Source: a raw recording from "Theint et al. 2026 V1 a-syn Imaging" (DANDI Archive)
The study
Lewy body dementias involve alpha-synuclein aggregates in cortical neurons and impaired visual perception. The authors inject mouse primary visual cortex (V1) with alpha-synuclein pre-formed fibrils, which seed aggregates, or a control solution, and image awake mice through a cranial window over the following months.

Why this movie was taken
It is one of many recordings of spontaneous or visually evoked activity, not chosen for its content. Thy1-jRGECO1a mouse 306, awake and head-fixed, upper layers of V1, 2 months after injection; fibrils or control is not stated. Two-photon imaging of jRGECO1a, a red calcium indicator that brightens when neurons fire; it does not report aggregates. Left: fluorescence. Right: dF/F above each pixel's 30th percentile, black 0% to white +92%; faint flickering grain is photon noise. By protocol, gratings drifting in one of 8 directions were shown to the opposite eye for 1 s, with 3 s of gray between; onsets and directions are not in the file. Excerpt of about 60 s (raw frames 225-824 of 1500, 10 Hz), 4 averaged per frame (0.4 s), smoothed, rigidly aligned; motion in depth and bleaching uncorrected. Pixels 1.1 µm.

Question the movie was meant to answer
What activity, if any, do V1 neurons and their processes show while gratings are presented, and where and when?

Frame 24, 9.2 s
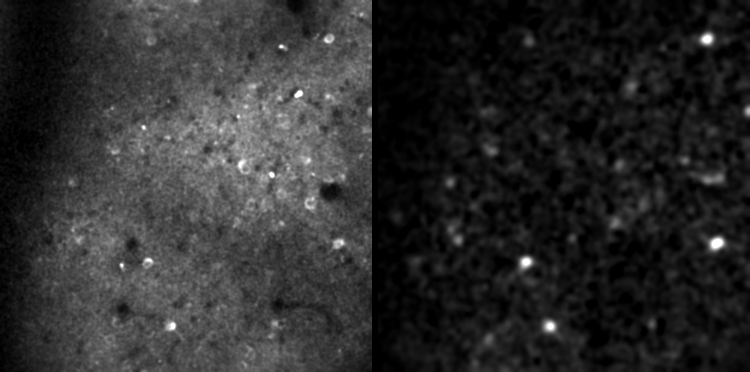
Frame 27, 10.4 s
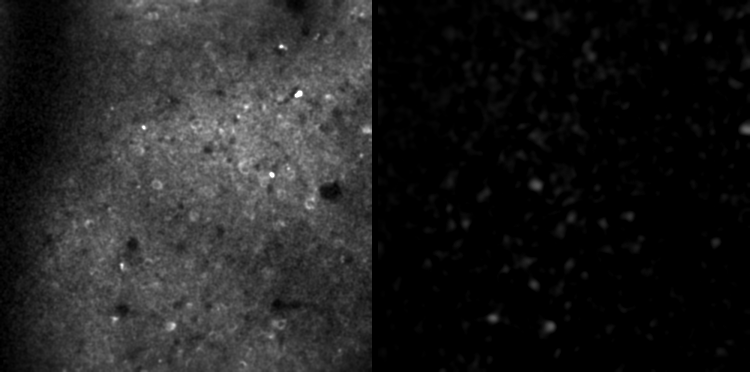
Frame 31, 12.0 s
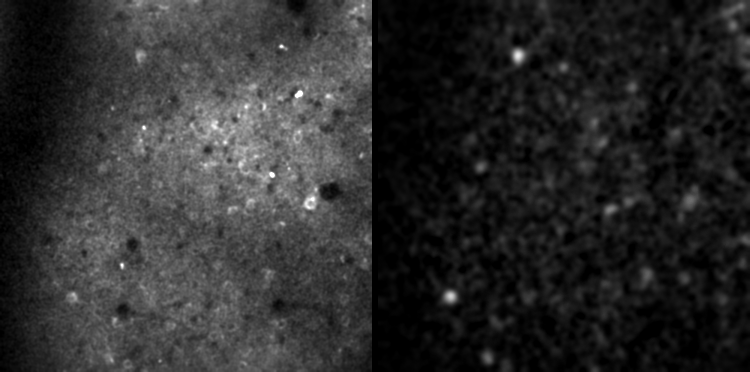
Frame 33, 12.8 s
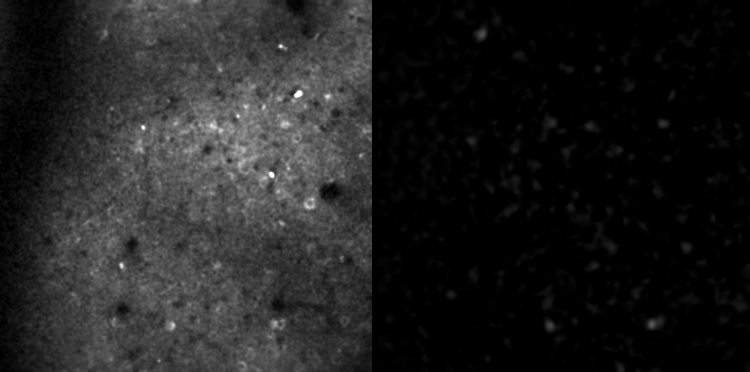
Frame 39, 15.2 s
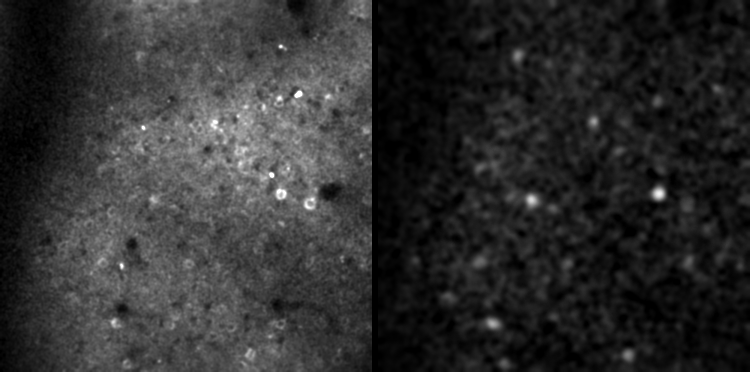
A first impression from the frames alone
A neuron that fires nearly alone about 1.2 s after three steps of one apparent orientation, a candidate orientation-selective OFF or rebound response. The same soma is bright at 2.4-3.2 s, almost alone at 18.4 s, and bright again at 50.4-50.8 s. The starting times 2.4, 18.4 and 50.4 s are each 1.2 s after the onsets at 1.2, 17.2 and 49.2 s, which are multiples of 16 s apart and so belong to one inferred orientation. Two of these steps (17.2 and 49.2 s) drive few somata at their onset, so a direction that looks ineffective may be signalled mostly after the grating ends. The earlier notes treated these as isolated bursts. The expected fourth event near 34.4 s is not shown, and only a weak signal is present at 34.0 s. The same soma also fires at 31.2-32.0 s, 2.0-2.8 s after another step, so the locking is imperfect.

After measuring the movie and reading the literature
Neuron fires around when the grating ends
In a mouse watching moving stripes, one visual-cortex neuron gave five strong bursts in a minute, four of them at about the time the stripes should have ended, but not reliably for one stripe orientation as the first reader proposed.

The decisive tests cannot be run: there is no stimulus log and only one grating duration. The orientation claim was tested and came out unsupported.

The soma is real. It sits at about (246,105) and brightens by 0.4-0.6 dF/F, six to ten times the noise, without a matching neuropil change. Its full trace alters the story told from stills. It has five strong events, near 2, 18, 22, 30-32 and 50 s. The one at 22 s was missed, the supposed exception at 31.2 s was already high at 30.8 s, and the predicted event at 34.4 s is nearly absent.

I recovered a clock from other cells. Event onsets in 210 somata cluster every 4 s, but not when the same mouse faced a black screen. Patterns repeat best at 32 s, then 16 s, and oppose each other at 8 s, as a fixed sequence in 45-degree steps would. The reader's inferred cycle is well supported, though still an inference.

Against it, all five strong events rise 0.72-1.34 s after the ON population in the left panel. That panel saturates, so I repeated the measure in the dF/F panel: four of five lie at 0.89-0.99 s, and the long 30-32 s event is ambiguous, 1.34 or 2.26 s. A 1 s grating predicts about 1.0 s. The timing half therefore survives for four of five events, in a cell chosen by eye and strongly active in five of 15 trials.

Others like it are few. One more soma of 73 in this field qualifies, which alone is not beyond chance (p=0.16). Mouse 271 has three of 54, against 0.11 expected and none in later control windows. The second field of mouse 306 has none of 60. A null that rotates whole trains does not single out this window, and the population offset bump is not significant. Frames of 0.4 s cannot separate grating end from late grating.

The orientation half does not survive. Three of five strong events belong to the named orientation, two do not. Allowing for the choice of orientation and latency, p is 0.14, and six of 210 somata are at least as selective. A test that plainly finds tuned ON responses finds no tuned late response in this movie, and this soma scores negatively. With at most two trials per direction, weak tuning could be missed.

Most likely this is an ordinary, unreliable offset or OFF-dominated neuron; a late grating response and chance alignment are live rivals. Its cause is untested. OFF responses are called well known, and orientation-selective late activity after brief flashes is published for mouse V1 (PMC4537103). The source paper could not be read. Alpha-synuclein cannot be implicated: the injection is unstated.

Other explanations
1. Late response during the drifting grating (simple cell waiting for its spatial phase, delayed input), about 25%. FOR: slow rises from 0.4-0.8 s; left-panel half-rise as early as 0.72 s. AGAINST: similar delay in 4 of 5 strong events across three inferred directions, where a phase-locked cell would usually vary (inference). Not separable at 0.4 s.
2. Spontaneous or state-driven firing that happened to align, about 23%. FOR: 5 of 15 trials, reader-chosen cell, p uncorrected, a 2 s burst from 30.4 s, weaker off-phase events (43.4, 53.0 s), correlated pair, no running or pupil data. AGAINST: tight delay in 4 of 5; 3 of 54 unselected cells in mouse 271.
3. Imaging or processing artefact, about 2%. Localised, 6-10 SD, small neuropil change; left-panel saturation was checked in the other panel.
4. Alpha-synuclein effect: untestable; injection not stated, aggregates not imaged.

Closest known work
Nearest: PMC4537103 (passages opened). Awake mouse V1 layer 2/3; a brief oriented flash gives an early response and an orientation-selective late reactivation of about 2 s, seen also by calcium imaging. Same: delayed activity after a grating. Differs: 17-50 ms flashes, late LFP activity not evident for flashes over 200 ms, nearly all cells; here 1 s drifting gratings and few cells. It calls the OFF response 'well-known'.
PMC2441438 (passages opened): ferret areas 17/18, OFF firing after stimulus offset in upper layers; static bright squares of 25-250 ms, population signals.
PMC9072422 (passages opened): mouse V1 calcium imaging, OFF cells 55%; OFF there means luminance decrement, not grating end.
PMC11015011 (passages opened): neurons inactivated by gratings, not firing at offset.
PMC7092962, PMC11039481, PMC7237886, PMC8643497 (keyword passages opened): no matching result seen.
Left as new: only another example, in jRGECO1a, of sparse firing near the end of a 1 s drifting grating; orientation tuning of it would be the newer part and is not shown.

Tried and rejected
Whole-frame brightness as a stimulus clock: weak 4 s peak, replaced by soma event onsets. Cross-validated tuning: ON tuning found (gain 1.34, SEM 0.18, so the test works); late tuning 0.07 (SEM 0.07) in the main movie, 0.12 (0.08) in rec_16235867, 0.21 (0.09) in mouse 271, possibly ON decay. Population bump at 1.2 s: p=0.07, 0.08 and 0.53. Mouse 271's cell firing in 6 of 7 strong events at 1.11-1.13 s: that apparent precision is partly interpolation between 0.4 s frames, so only the frame is meaningful. Its repeats by direction: p=0.22. Could processing have made this? Averaging four raw frames limits timing to about 0.2-0.4 s; left-panel clipping biases half-rises early, and the dF/F panel removed most of that spread; the 60 s excerpt gives at most two trials per direction, so tuning is underpowered.

